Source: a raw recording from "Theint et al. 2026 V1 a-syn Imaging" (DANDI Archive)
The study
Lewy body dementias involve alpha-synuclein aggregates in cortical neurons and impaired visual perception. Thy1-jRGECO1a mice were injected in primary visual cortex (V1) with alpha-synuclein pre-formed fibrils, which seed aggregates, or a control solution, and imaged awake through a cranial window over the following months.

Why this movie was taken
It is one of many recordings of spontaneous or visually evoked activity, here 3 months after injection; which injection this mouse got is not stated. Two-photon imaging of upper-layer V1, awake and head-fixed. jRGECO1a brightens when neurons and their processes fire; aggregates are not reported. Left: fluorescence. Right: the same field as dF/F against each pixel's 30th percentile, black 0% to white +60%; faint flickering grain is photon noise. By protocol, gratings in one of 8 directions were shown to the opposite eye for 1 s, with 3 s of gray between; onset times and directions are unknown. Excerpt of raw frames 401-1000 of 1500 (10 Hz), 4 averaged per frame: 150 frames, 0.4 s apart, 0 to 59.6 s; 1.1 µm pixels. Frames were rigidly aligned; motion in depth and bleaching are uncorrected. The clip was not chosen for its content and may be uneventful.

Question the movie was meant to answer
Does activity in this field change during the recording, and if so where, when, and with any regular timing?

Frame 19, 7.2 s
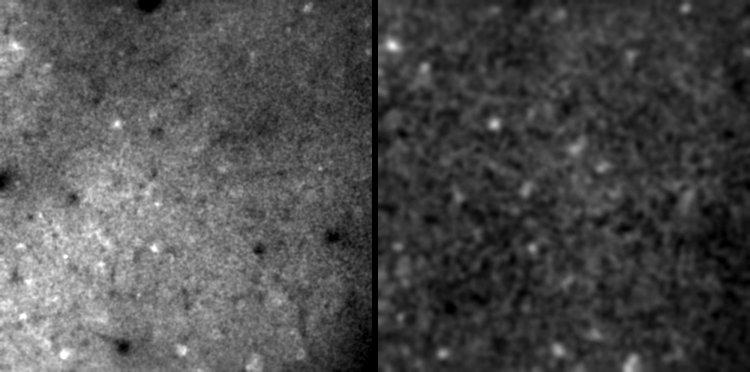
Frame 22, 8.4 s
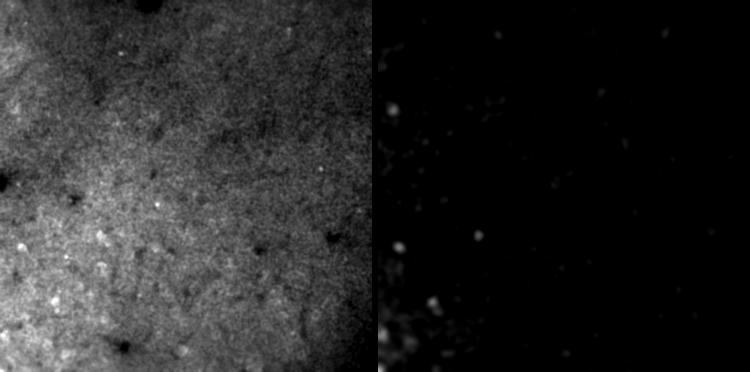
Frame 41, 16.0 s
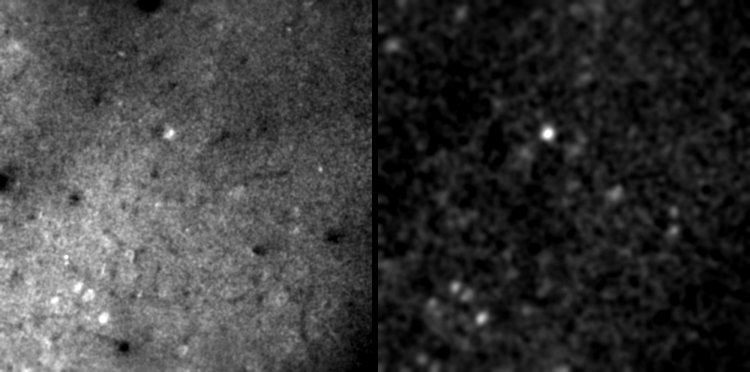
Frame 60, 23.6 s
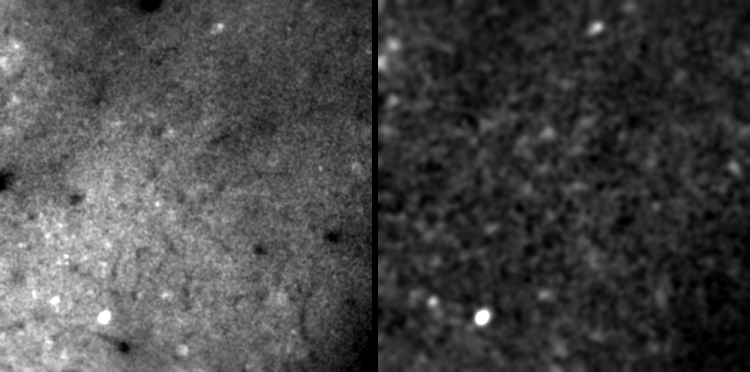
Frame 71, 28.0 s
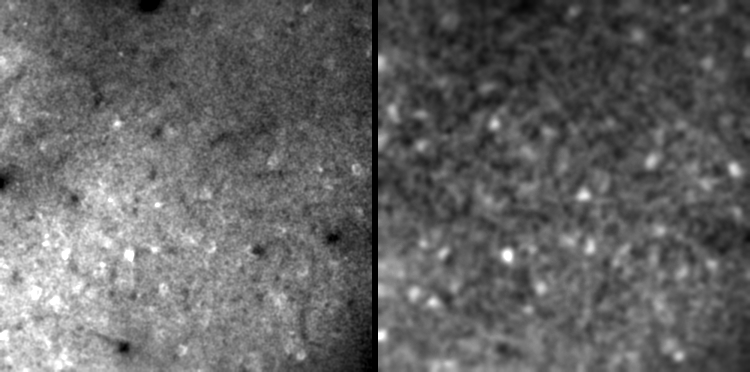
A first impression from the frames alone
The every-cycle neuron has a graded amplitude that also tends to repeat at 32 s. The summary was puzzled that this cell fires in every cycle although direction should vary. Its strength is not constant. It is very bright near 4.0, 23.6, 35.6 and 55.6 s, moderate near 16.0 and 47.6 s, and hardly above its surroundings at 28.0 s and weak at 59.6 s. These form pairs about 32 s apart with similar strength, even though the neuropil at 28.0 s is among the highest. An exception is 20 s (moderate) against 51.2 s (strong). An untuned response or subthreshold-lifting drive on every grating plus a direction-dependent gain would give this pattern. Arousal alone would make its size follow the neuropil, which it does not.

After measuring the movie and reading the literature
Neuron answers every grating, some directions more strongly
One visual-cortex neuron fired in all 15 four-second cycles, almost certainly to the gratings, and its response strength varied about 3.5-fold in a way that fits a broad preference within a repeating eight-step stimulus order.

The test that would settle this, a tuning curve against the stimulus log, cannot be run: the file has no log. What follows is inferred from timing and from the other cells.

A soma above and left of the lower vessel responds in 15 of 15 four-second cycles, every peak at least five times its off-cycle noise. The responses are unequal, about 3.5-fold when clipped pixels are left out, and they do not scale with the neuropil. The first reader's near-silence at 28 s is a sampling slip: the cell fires at 27.6 s, one frame earlier.

By itself the cell gives only weak evidence of a 32 s repeat. Lag 8 has r = 0.70-0.74 (p = 0.02-0.04), but lag 5 nearly matches it, three of seven pairs differ by 47-72%, and correcting for choice of lag gives p about 0.2.

The surrounding population makes the case stronger. With a correction for scanning response phase, activity patterns repeat after eight cycles in 4 of 4 other grating movies, borderline in this one without the cell (p = 0.05), and not in the black-screen movie. In four of five grating movies, similar stimuli sit three presentations apart (weakly in mouse 904, not in mouse 123). Cells shared by two recordings align at the offset that frame counting predicts (p = 0.002). So the order looks fixed and repeated. That the classes are directions stepped by 135 or 225 degrees is my inference.

Placed on this order, the cell prefers two adjacent stimuli and answers the rest at a third to a half of that strength. The fit predicts left-out cycles (R2 0.57, p = 0.0014), while neuropil and whole-field amplitudes do not fit at all. Against this, the cell alone does not single out that order (17th of 2,520, and 43rd-168th for core pixels), and the fit weakens to p = 0.03 without neuropil subtraction. Random gain on an untuned cell remains possible (about 15%), and state may add to the variability.

Averaging, alignment or clipping could not create the rhythm; clipping compresses the largest peaks, and a one-minute excerpt holds fewer than two full sequences.

Broadly tuned and untuned responsive neurons are well documented in mouse V1; the nearest paper I opened is PMC5955581. This cell is rare by a strict criterion (1 of 167 here, 0 of 701 elsewhere), but nothing links it to alpha-synuclein. The source paper could not be opened. The small gain is practical: the stimulus order may be recoverable from the recordings.

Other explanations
1. Untuned response with random trial-to-trial gain (0.15). For: the lag-8 result is marginal in this cell, three of 7 pairs disagree, and V1 single trials are very variable. Against: ring fit p = 0.001-0.03 with leave-one-out prediction, on an order fixed from other cells.
2. Arousal or movement gain as main cause (0.03). Against: amplitude is unrelated to neuropil and whole-field peaks, which neither fit the ring nor repeat. For a contribution: the residual after the ring fit correlates modestly with neuropil (r = 0.43, n = 15), so state may explain part of the mismatched pairs. No running or pupil data.
3. Focus, motion or stimulus-light artefact (0.01). Against: a compact soma brightens 19-48% while neuropil rises less and without proportion; no 4 s cells in the black-screen movie (0 of 216). Depth motion is uncorrected.
4. Drift or adaptation (0.01). Against: mean first-to-second-pass change +0.03 dF/F.
Processing: four-frame averaging gives exactly 10 frames per 4 s cycle, so it cannot create a varying amplitude by aliasing, though fixed 0.4 s bins blunt peaks. Rigid alignment, display clipping and the 30th-percentile baseline cannot create a 4 s or 32 s cycle; clipping only compresses large peaks. The 60 s excerpt limits the test to under two full sequences.

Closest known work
Nearest: PMC5955581 (passages opened), two-photon imaging of L2/3 excitatory V1 neurons with 12 directions. 3023 of 4535 cells responded, tuned and responsive-but-untuned cells coexist, single trials vary strongly, and the pseudo-random order was kept between blocks. Same: graded or weak tuning with variability under a repeated order. Differs: population study with a known log. Left as new here: one example cell in this dataset and the inferred repeated order.
PMC4460767 (passages opened): VIP and PV cells in mouse V1 are more broadly tuned than putative pyramidal cells. Same: response to many directions. Differs: identified interneurons.
PMC7092962 (passages opened): selectivity indices and depth dependence in V1; no comparable single cell in the passages read.
PMC8643497 (term search inside the paper): alpha-synuclein seeding with cortical imaging; no grating experiment found.

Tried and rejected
- Natural (step 1) order: ranks 2508 of 2,520 in the main movie at the fold-chosen phase.
- First registration to rec_16236309 used the wrong overlap (r = 0.04); its trace and offset scores are void. Corrected in checks (r = 0.96).
- Main against rec_16236324 does not register above a flipped null (0.30 against 0.33).
- At a single fold-chosen phase, mice 123 and 904 showed no lag-8 repeat (p = 0.97, 0.12); scanning phase with correction finds it, so the fold had picked the wrong phase there. The single-phase result for the main movie (p = 0.009, a check, with this cell included) weakens to 0.0525 when scan-corrected without it.
- Rim-pixel saturation check: too weak, no repeat.
- Every-cycle cells at thresholds 2, 2.5 and 3 with phase scan: none besides this one. The threshold is strict; other cells reach 64-79% of cycles.
- One call failed midway on an array length error and was completed in a check.

